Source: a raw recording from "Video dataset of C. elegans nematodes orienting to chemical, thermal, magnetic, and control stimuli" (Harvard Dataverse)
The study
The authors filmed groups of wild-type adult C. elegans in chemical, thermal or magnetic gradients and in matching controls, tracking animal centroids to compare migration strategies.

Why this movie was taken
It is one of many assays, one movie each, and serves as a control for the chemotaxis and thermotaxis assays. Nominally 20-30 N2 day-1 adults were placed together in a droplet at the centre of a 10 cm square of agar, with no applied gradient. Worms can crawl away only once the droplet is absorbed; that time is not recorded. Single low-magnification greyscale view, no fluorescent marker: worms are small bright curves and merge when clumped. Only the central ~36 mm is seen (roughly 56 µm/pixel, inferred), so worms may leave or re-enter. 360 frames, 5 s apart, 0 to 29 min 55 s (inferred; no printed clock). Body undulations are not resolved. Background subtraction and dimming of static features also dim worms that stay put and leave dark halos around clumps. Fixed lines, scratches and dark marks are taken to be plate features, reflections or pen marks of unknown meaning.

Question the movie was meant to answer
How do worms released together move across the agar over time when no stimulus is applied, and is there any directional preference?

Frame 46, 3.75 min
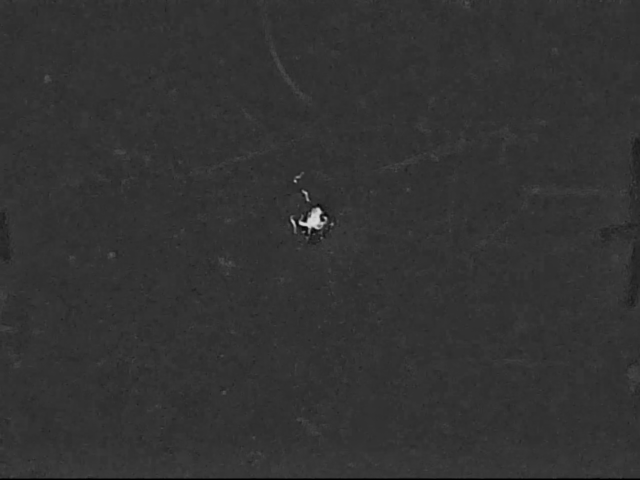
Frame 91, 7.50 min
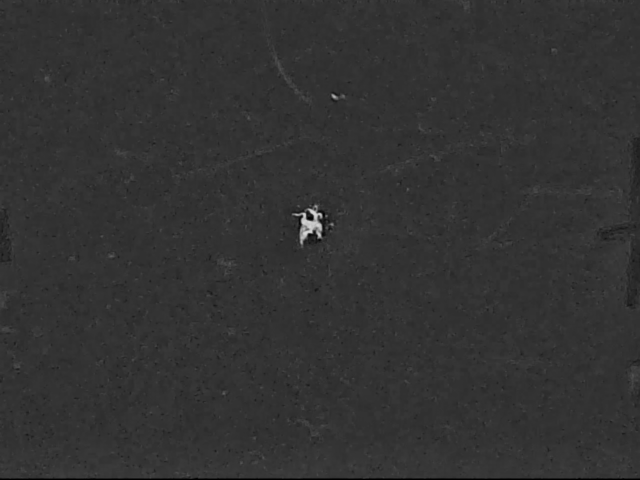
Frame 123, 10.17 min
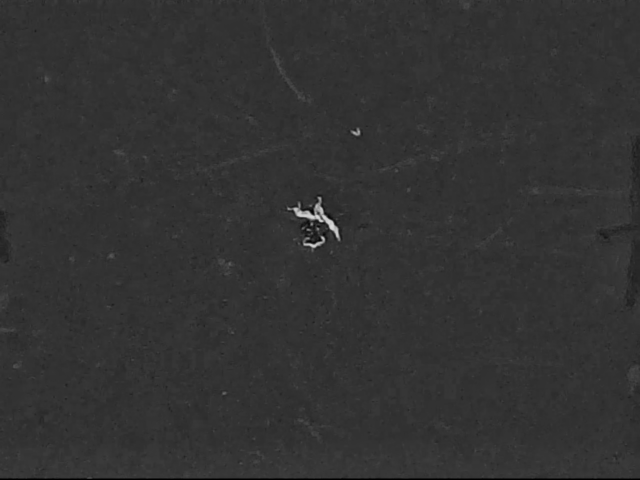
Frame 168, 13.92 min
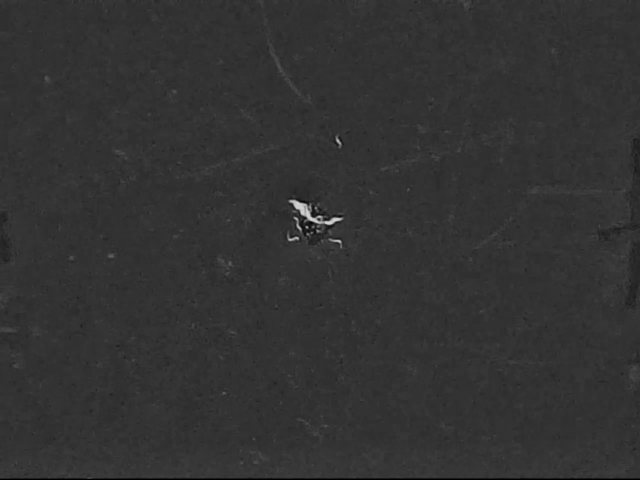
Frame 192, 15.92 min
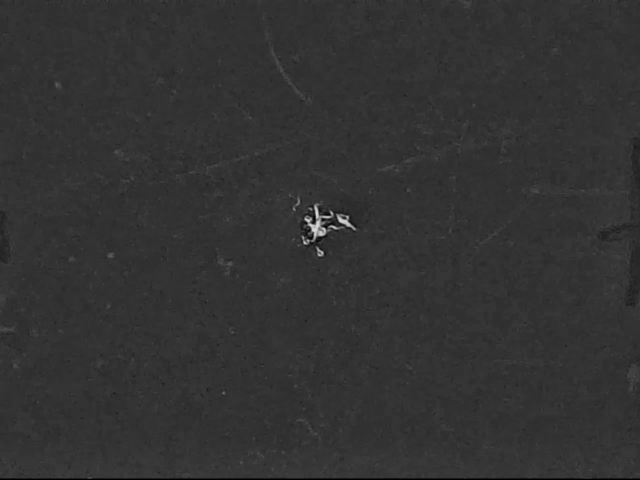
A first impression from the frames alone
About threefold speed step between the early explorer and all later runners, with no clear intermediate phase. The notes follow the early explorer at about 0.07-0.09 mm/s over roughly 12 min and several loops, so this is not just a pause. From about 18 min most runs are 0.2-0.28 mm/s, beginning with the first lasting escapee. Residual wetness could slow early crawling. So could a swim-to-crawl or off-food search-to-dispersal transition, or a slow individual. Locomotor speed and release from the clump seem to change at about the same time, so one physical or behavioural switch could drive both. The weakness is that only one long early track exists.

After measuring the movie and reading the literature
One slow early worm; speed switch not shown
The single worm that first left the clump for long crawled about two and a half to three times slower than later ones, but brief excursions by others and a sister plate show faster early worms too, so a switch of the whole plate is not shown and one slow animal is the likeliest, untested, explanation.

First, what could not be tested. Only one worm (n=1) made a long early track, it cannot be followed after about frame 178, and undulation is unresolved. So the cause is inferred.

The speed gap itself is real. The explorer moves a median 7.1 px per 5 s (about 0.08 mm/s on the inferred scale), never above 13.7, and stays flat for 12 min. All late free steps have bin medians of 18.0-22.0 px, a ratio of about 2.5-3.1. My pooled 20.4 px came from 13 of 18 late track pieces and omits slower ones, so it is slightly high. None of the 18 pieces is as slow as the explorer, but 1 of 15 with full 1-min windows spends 31% of them below 9 px. Nearly nothing is outside between frames 181 and 220, so 'no intermediate phase' is merely unobserved.

The proposed single switch is not supported. In the same movie, 2 of 2 excursions that I could link by hand were faster than the explorer at the same moment: 12-27 against 1-9 px at frames 43-47, and 8-24 against 0-8 at 163-167. They are short, beside the droplet and chosen for visibility; automatic near-clump steps at frames 41-60 and 121-140 were slow. The stronger case is LINCTRL_1: at frames 14-30 three escapees on one plate moved at 10.0, 17.3 and 4.6 px. LINCTRL_2 has tracks near 20 px in its first frames.

Evidence against my reading: free speeds are higher late than early in 3 of 3 other controls, slightly in LINCTRL_2 and clearly in LINCTRL_1 and LINCTRL_6, whose one lone early escapee was slow. LINTTX_2 falls instead. It is also a coincidence that the slowest worm left first, and the gap is wider than the on-food spread in PMC3374838. I therefore hold one slow animal or low-speed state at about 58% and a gradual worm-by-worm speed-up after transfer at about 27%. Plate wetness, gait change and artefact are unlikely; subsampling to 5 s and the 30 px link limit both shorten fast paths, not slow ones.

The nearest paper I opened, PMC3610905, reports that worms with identical history differ most soon after an environmental change. What is left as new is one slow early escapee in one file. The source preprint was not found, and the part of the record I saw does not report it.

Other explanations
(a) Gradual, worm-by-worm speed-up after transfer (search state, recovery from washing): about 27%. For: higher late free speeds in 3 of 3 other controls; 0-15 min behaviour after transfer is unusual in print (PMC3610905). Against: flat explorer speed; early fast worms in LINCTRL_1, LINCTRL_2 and 2 hand-linked excursions here; LINTTX_2 goes the other way.
(b) Residual wetness slowing the whole plate: about 6%. Against: explorer slow up to 190 px (about 10 mm) out with no drying trend; concurrent faster worms. A film on that one worm is not excluded.
(c) Swim-to-crawl transition: about 2%; undulation unresolved, no transition seen in the track.
(d) Imaging or tracking artefact: about 2%. The 5 s subsampling shortens curved paths for all worms, fast ones most, so it cannot create the gap; multi-lag ratios of 2.7-2.9 exclude jitter; the 30 px link limit cannot slow a worm whose largest step is 13.7; mixed speeds at one time exclude a changed frame interval. Background dimming can hide motionless worms, and the beyond-60 px selection favours late worms that travel far, so the ratio may be inflated, though the explorer passed the same selection.
(e) Smaller or younger worm as sole cause: about 5%; length and area at the low end but in range.

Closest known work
PMC3610905 (passages opened), nearest: worms with identical history behave differently from one another, most so early after an environmental change, and 0-15 min behaviour differs from later. Differs: single worms' hidden-Markov locomotor states over hours, no droplet or escape. Left as new: only the description of one slow early escapee in this file.
PMC3374838 (passages opened): wild-type animals hold near-constant speeds; between-individual SD 0.023-0.031 mm/s on bacteria. Differs: mean tracks about 53 s, SDs on food. The explorer's gap of about 0.15 mm/s is several of those SDs, so ordinary variation of that size alone would not predict it.
PMC12310198 (passages opened): off-food search explained by gradual stochastic decay of reorientations without discrete states; not about speed.
PMC8660023, PMC2762077, PMC10752585 (not opened; abstracts): roaming/dwelling states on food; related only in kind.

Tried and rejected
Explorer speed ramp: none. Clump turnover as a plate-wide speed proxy: rises gradually, confounded by loosening. Changed frame interval in LINCTRL_1, whose mean seemed to double near f58: rejected, since 18 and 10 px/frame worms coexist before then; the first tracker's 90 px area limit had missed the fast one. Body size: low but in range. Re-identifying the explorer after f178: not possible; k88 and k102 reached about 17-22 px/step. One script failed on its last lines and that part was rerun.

